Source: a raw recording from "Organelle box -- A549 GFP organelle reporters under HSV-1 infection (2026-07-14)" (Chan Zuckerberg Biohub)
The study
Live A549 human lung adenocarcinoma cells, each well carrying one GFP-tagged organelle marker (NCLN, EDC4, ATG101, MAP1LC3B, PNPLA2 or ATP1B3), are left uninfected or given mCherry-tagged herpes simplex virus 1 (HSV-1) at MOI 3 and imaged on a spinning-disk confocal every 3 h.

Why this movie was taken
It is one of 32 infected fields (wells C4, D4) for MAP1LC3B, with 18 uninfected fields (wells A4, B4) for comparison; the collection follows organelle markers during infection. This field is in well D4 and was not chosen for what it shows. Top left: GFP-MAP1LC3B (autophagosome marker), a maximum projection that may not span the cells' whole depth. Top right: label-free phase, one plane. Bottom left: the virus's mCherry, which reports infected cells, one plane. Bottom right: Hoechst (DNA), one plane. Six frames, at 0, 3, 6, 9, 12 and 15 h after virus addition; 0.351 µm per pixel. Fluorescence is reduced in size and shown at fixed contrast with gamma 0.7; the brightest parts can saturate. Bleaching, drift and focus are uncorrected, and cells can move, divide or detach unseen between frames.

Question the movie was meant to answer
Do the GFP-MAP1LC3B signal, the cells' shape, the viral mCherry and the nuclear DNA stain change over 15 h after virus addition, and if so when, where and in which cells?

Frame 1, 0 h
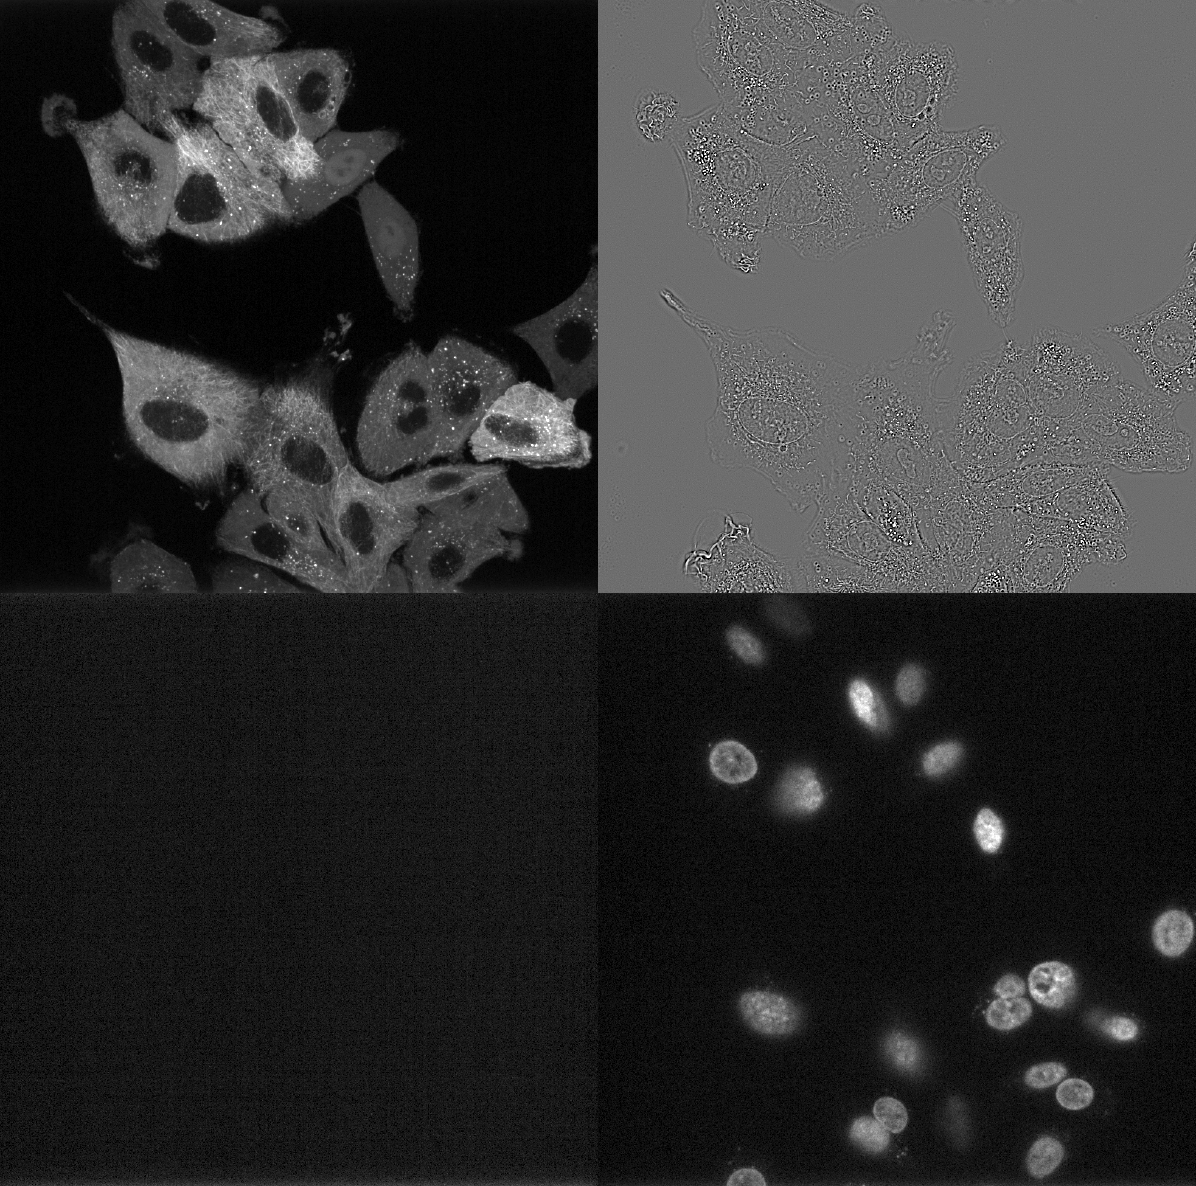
These A549 lung epithelial cells are at the baseline of an infection, with autophagy probably running at a basal level. GFP-MAP1LC3B exists as a soluble pool that, when autophagy proceeds, is joined to phosphatidylethanolamine on forming autophagosomes, so lipidated LC3B gathers into puncta that later fuse with lysosomes. Most cells here show diffuse cytoplasmic LC3B with a scatter of small puncta, consistent with basal autophagy, although puncta counts alone cannot separate formation from slow clearance. In the brighter cells LC3B also traces fine filaments, probably microtubules, which fits its origin as a microtubule-associated protein light chain. Expression varies widely between neighbours, and the reporter is largely excluded from nuclei except in a couple of dim cells.

HSV-1 delivers its DNA to the nucleus, where it transcribes, replicates and packages its genome. In other work its ICP34.5 protein binds Beclin-1 and restrains autophagy, though the effect depends strongly on cell type [PMC9655901], and viral replication compartments enlarge the nucleus and push host chromatin to its edge [PMC5378911]. The experiment asks how LC3B, cell shape and DNA respond. No viral mCherry is detectable, as expected before viral gene expression. The cells are flat, spread and attached, with mostly oval nuclei, several of them out of focus. One cell already has a divided or multilobed nucleus, so that feature predates any viral effect.

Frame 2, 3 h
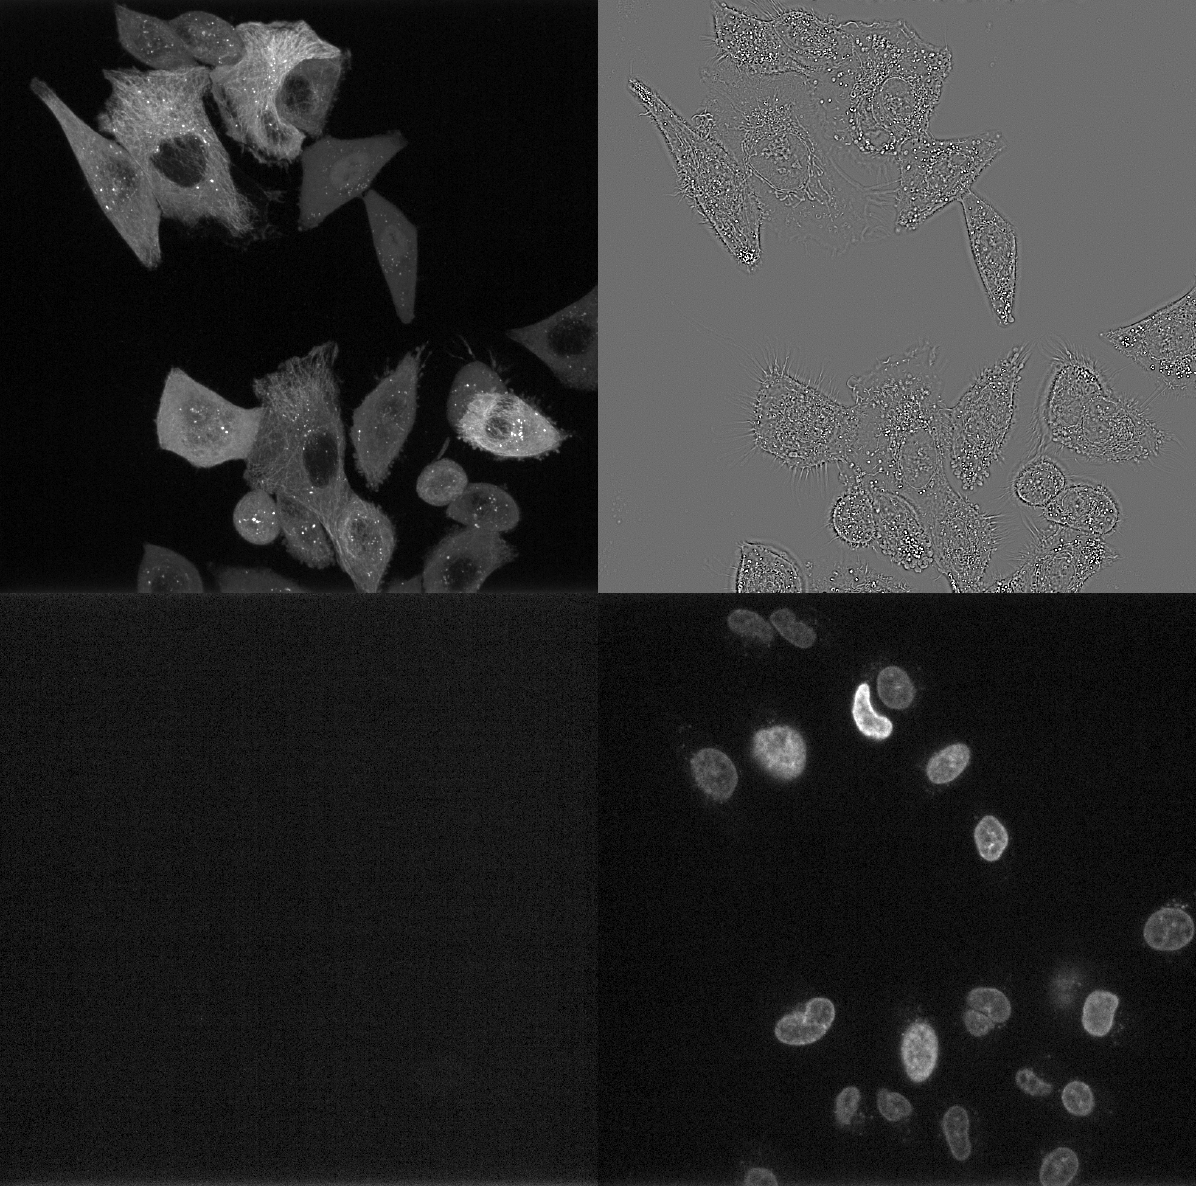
Over these 3 h many of the cells pull in and loosen from their neighbours, before mCherry is detectable in all but one of them. The area they cover falls by about a fifth, gaps open in both clusters, and fine spikes, probably retraction fibres still anchored to the substrate, ring several cells. Uninfected fields of the same experiment gain about 15% in covered area over the same hours, which favours an effect of the virus over imaging stress. Incoming virion proteins or early viral genes acting on cytoskeleton and adhesion are a plausible cause, though nothing here reports which. Two cells in the lower cluster have become nearly round, and their Hoechst shows small, irregular nuclei without condensed chromosomes, which argues against mitosis. The right-hand one of the two gives a first trace of mCherry, barely above background and filling its outline.

LC3B shows no field-wide surge of puncta. A few contracted cells carry larger, brighter puncta, which could reflect fusion, slowed clearance or crowding as cells thicken. LC3B filaments persist in spread cells. Signal now covers some formerly dark nuclei, probably thicker cytoplasm projected over them. Several nuclei are indented, and one is crescent-shaped against its neighbour's, suggesting mechanical deformation.

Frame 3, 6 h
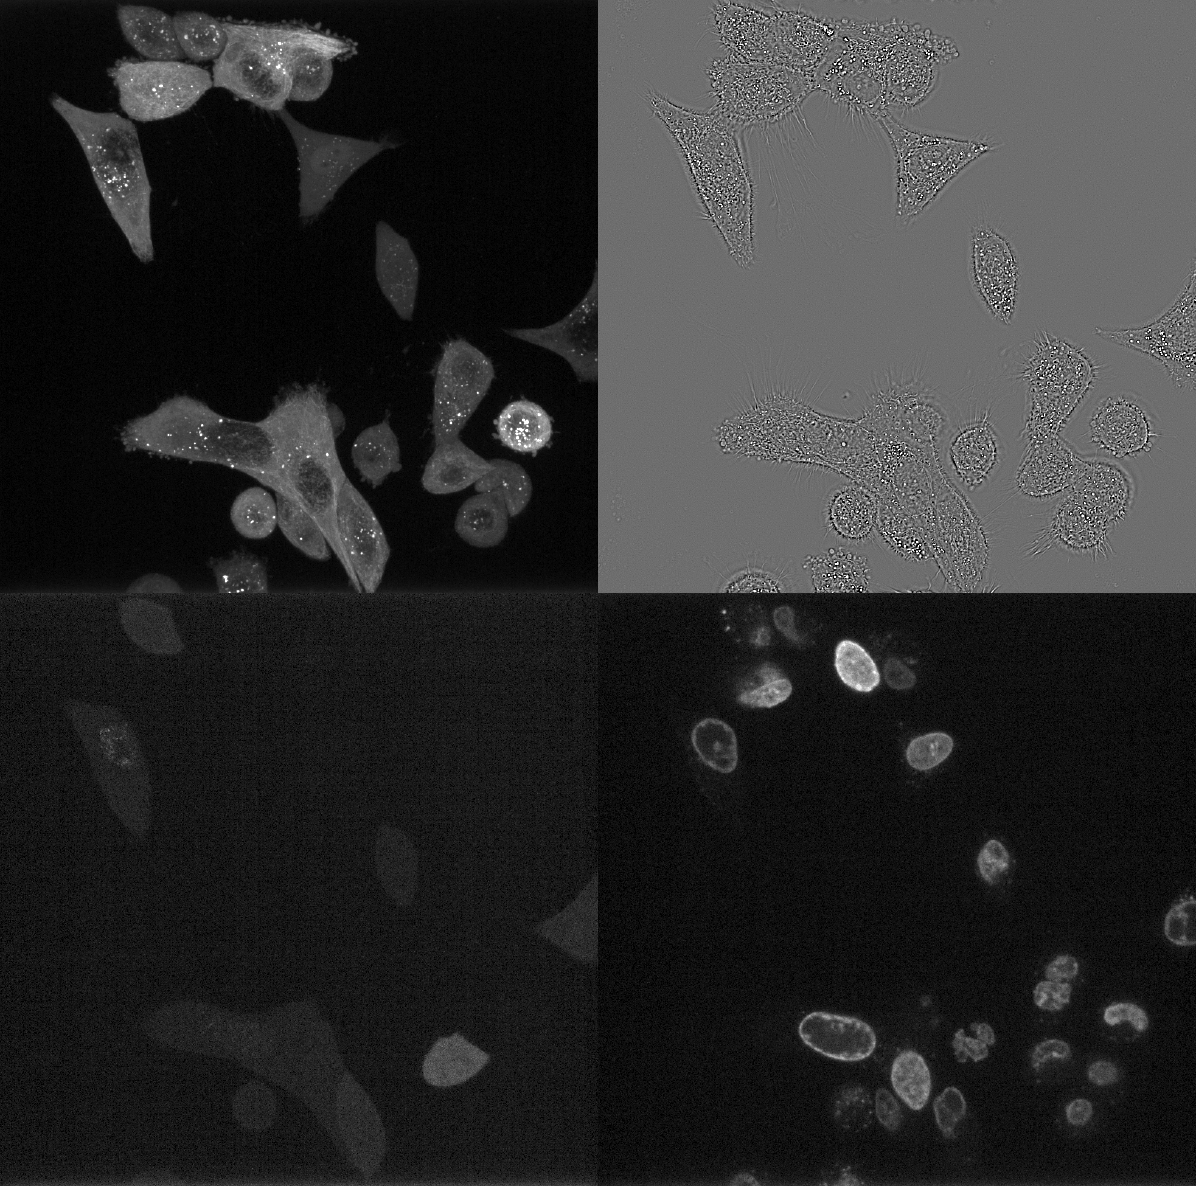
Viral gene expression is now plain in a subset of cells, and several nuclei are being reorganised. Viral mCherry is strongest in the small lower-right cell, probably the rounded cell that gave a trace at 3 h. In the elongated upper-left cell it also forms nuclear foci within a Hoechst-poor interior, probably viral replication or assembly compartments, though the tagged protein is not specified. This nucleus and others in mCherry-positive cells now have chromatin rims around dark centres, as expected if compartments displace host DNA. The lower-left cell's formerly bilobed nucleus is now oval and roughly 40% larger in section, probably swollen. Nuclear change and mCherry do not match perfectly: one shrunken, mCherry-dim cell has a deeply lobed nucleus.

The lower-left cell and the central cell beside it differed sharply in LC3B level at 3 h; they now share one mCherry level with no step between them, an early hint that their cytoplasms may have joined.

LC3B puncta brighten near the nucleus in the elongated infected cell, but also crowd a bright, rounded cell without clear mCherry, so formation, blocked clearance and rounding remain possible. Contraction continues. LC3B filaments persist in the lower cluster, including around its nuclei, while rounded cells lose them. The crescent nucleus appears to have become oval, supporting reversible mechanical deformation.

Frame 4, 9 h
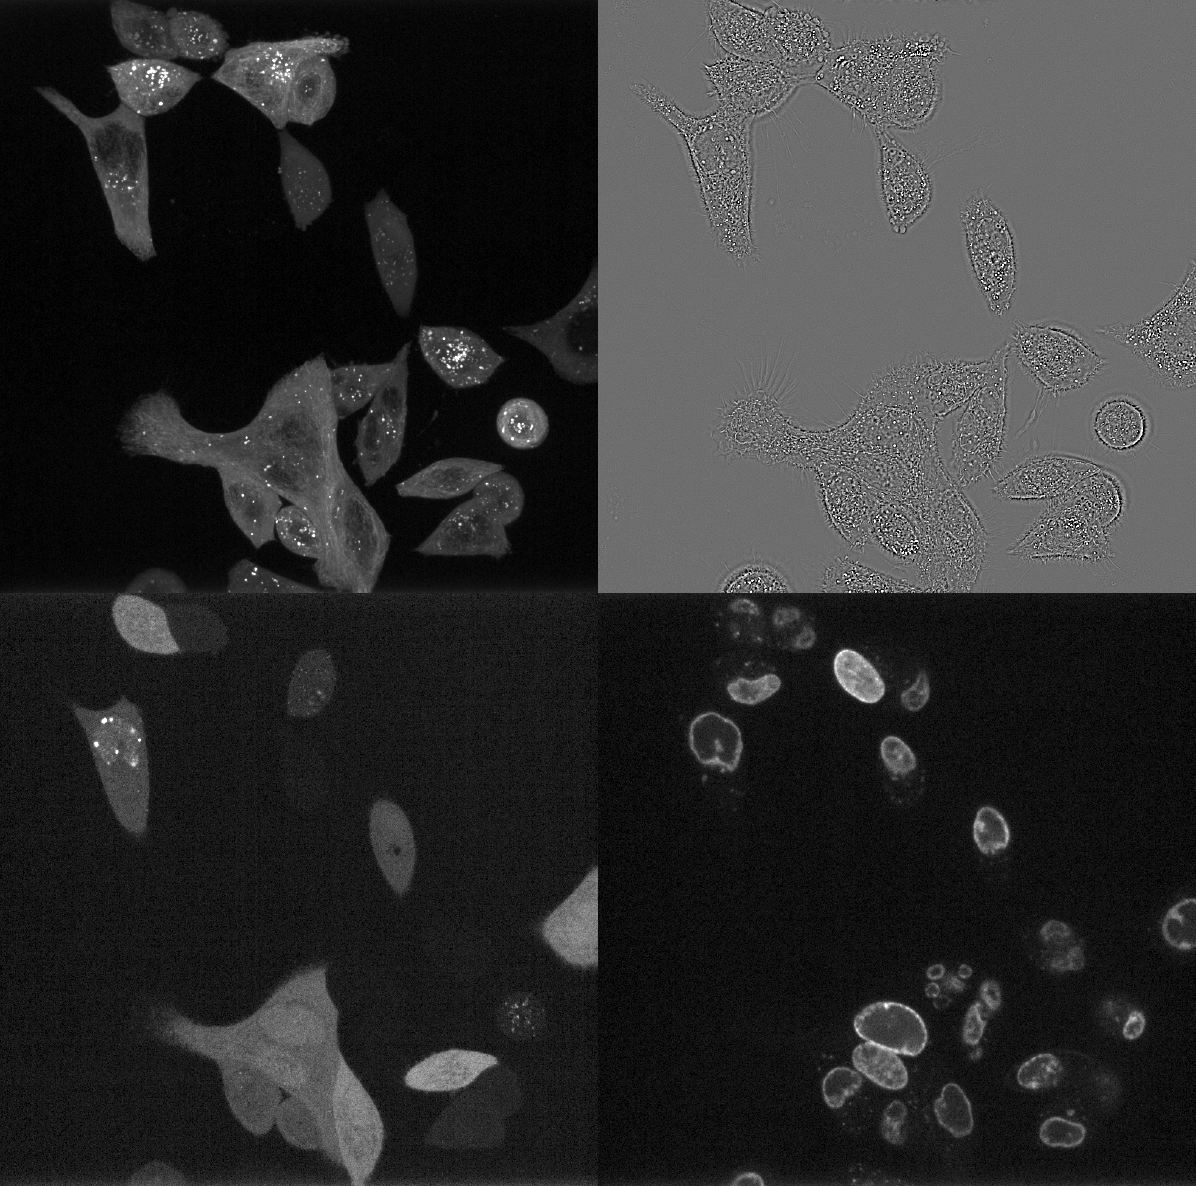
Viral gene expression accelerates but remains asynchronous. Diffuse mCherry rises sharply across the lower cluster and in several isolated cells, the small upper-centre cell turns positive with small foci, and others stay near background. In the elongated cell, the nuclear speckles give way to fewer, brighter foci as the nucleus grows by about a third in section and its chromatin is pressed into an indented rim, probably by growing or merging viral compartments.

In the lower cluster, the large emptied nucleus of the left cell now lies against the central cell's still-textured nucleus, in cytoplasm with one mCherry level and no visible border. Cell-cell fusion is the likeliest reading, although the membrane is not labelled. The rounded cell with crowded LC3B at 6 h now shows mCherry puncta, so it was probably already infected.

LC3B puncta enlarge and cluster most in three cells with little or no mCherry, whereas several strongly mCherry-positive cells have few. Uninfected fields have far fewer such bright puncta. The pattern fits viral restraint of autophagy in expressing cells, but the rounded cell and a small mCherry-positive cell under the lower cluster, full of large puncta, break it, and slowed clearance remains possible.

Several contracted cells have respread, so earlier rounding was partly reversible. Clustered small nuclear bodies beside the lower cluster suggest nuclear fragmentation or extreme lobulation.

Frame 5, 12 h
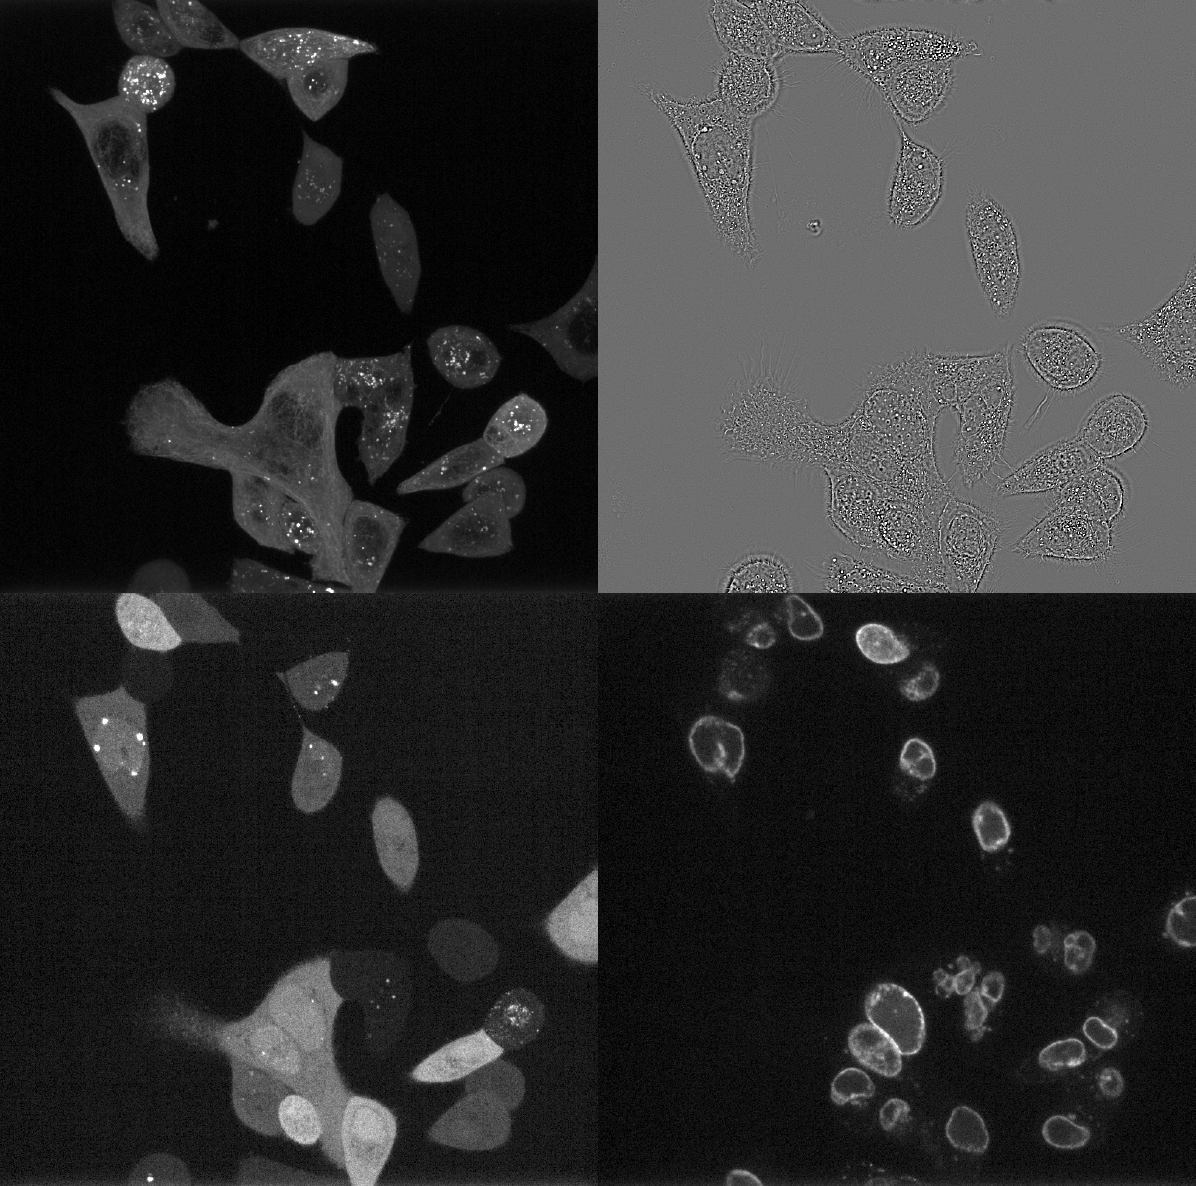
Viral gene expression reaches later-starting cells, and mCherry brightens across most of the field. The small upper-centre cell, already positive at 9 h, more than doubles its mCherry and its foci brighten; its neighbour below, barely above background then, now shows diffuse mCherry with small foci, and its formerly even nucleus has split into a chromatin rim with septa, probably around viral compartments. The elongated cell keeps a few large mCherry foci, now mostly along its nuclear margin.

LC3B puncta thin out in the rounded-up right-hand cell, whose faint mCherry is now clear, and dim slightly further in the elongated cell, which would fit viral restraint of autophagy, though faster clearance is possible. Against this, a rounded cell under the lower cluster becomes one of the strongest mCherry expressers while still packed with large puncta, and puncta increase in the weakly mCherry-positive cells beside the cluster, whose shared boundary is hard to see. One upper cell stays near mCherry background in its cytoplasm, with many puncta and an intact, textured nucleus. Its upper-left punctate neighbour has rounded and is now faintly mCherry-positive; its dim Hoechst may just be out of plane. LC3B filaments remain visible around the lower cluster's nuclei, so a microtubule-like network survives in strongly expressing cytoplasm.

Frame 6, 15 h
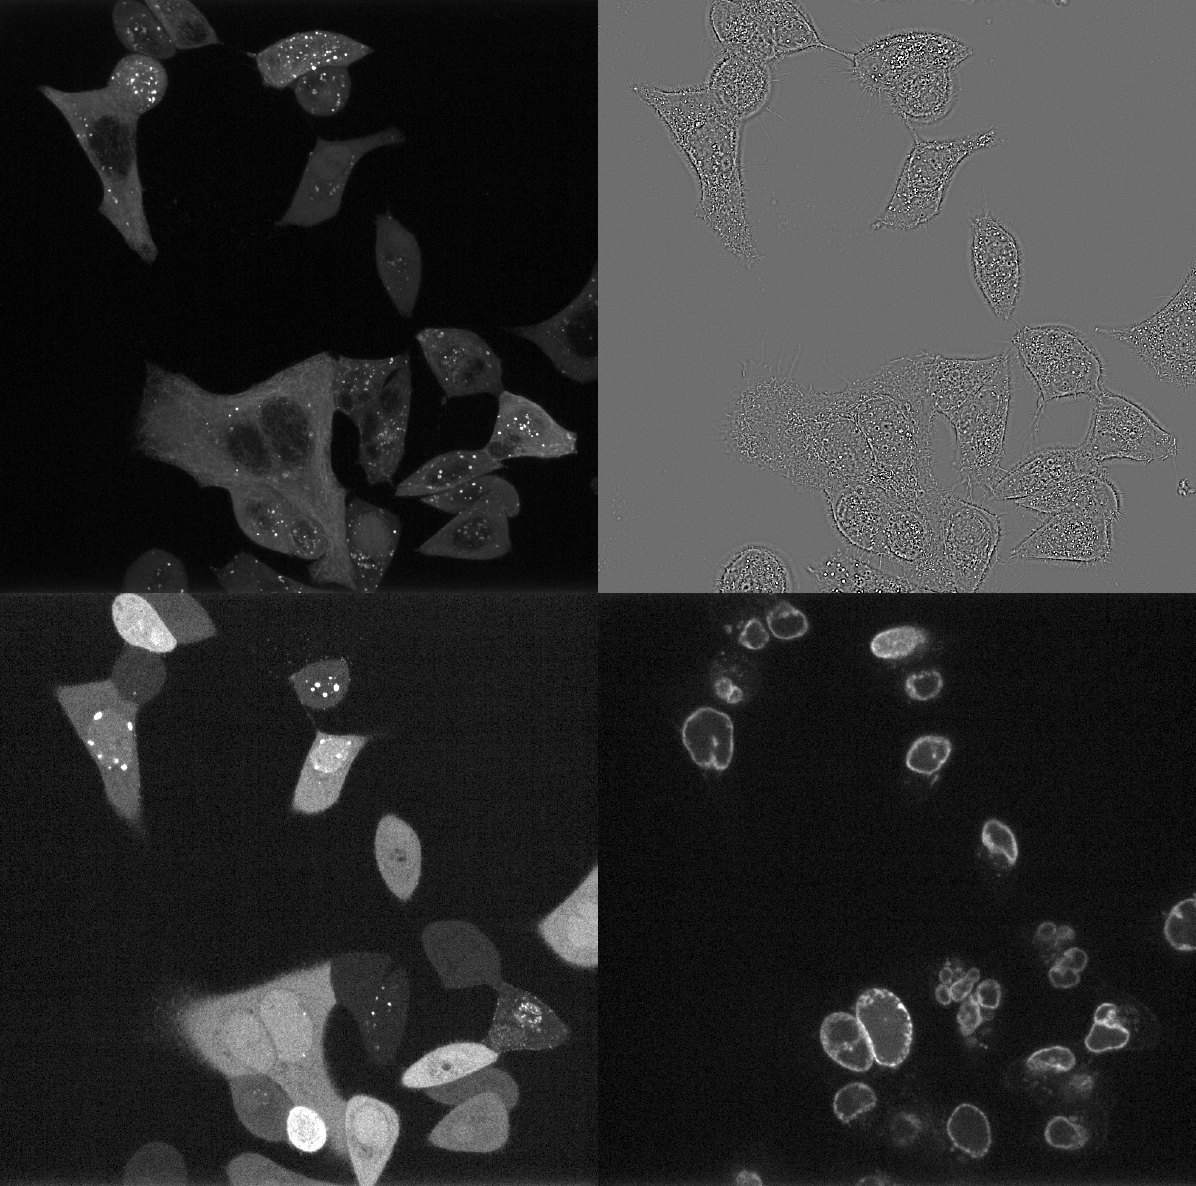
Viral gene expression keeps rising, and nuclear foci multiply in the later-starting cells. The small upper-centre cell goes from two or three bright mCherry foci to about six, while the neighbour below brightens sharply, with mCherry enriched in its nucleus and foci along the rim. This fits maturing viral compartments. In the lower cluster's continuous cytoplasm the second nucleus has now emptied too, so two nuclei with chromatin rims, one of them beaded, lie side by side; fusion remains the likeliest explanation, though its moment was not seen.

LC3B puncta now fade in many cells: beside that cluster, in the right-hand and upper-left cells, and in the most strongly mCherry-positive rounded cell. They brighten clearly in one strongly mCherry-positive lower-right cell and modestly in a bottom cell, so viral restraint of autophagy is not a sufficient explanation. In that bottom cell the diffuse LC3B is now brighter in the nucleus than in the cytoplasm, a redistribution not seen there before. Diffuse LC3B dims in most cells, which fits host shutoff, known from other HSV-1 work [PMC7925104], but bleaching or turnover could contribute.

The upper punctate cell keeps its filled nucleus and has no diffuse mCherry, only a few faint specks. Two rounded right-hand cells respread, so that rounding was not terminal. The rounded upper-left cell now shows a small, lobed nucleus, supporting a focus effect at 12 h. No cell visibly lyses by 15 h.

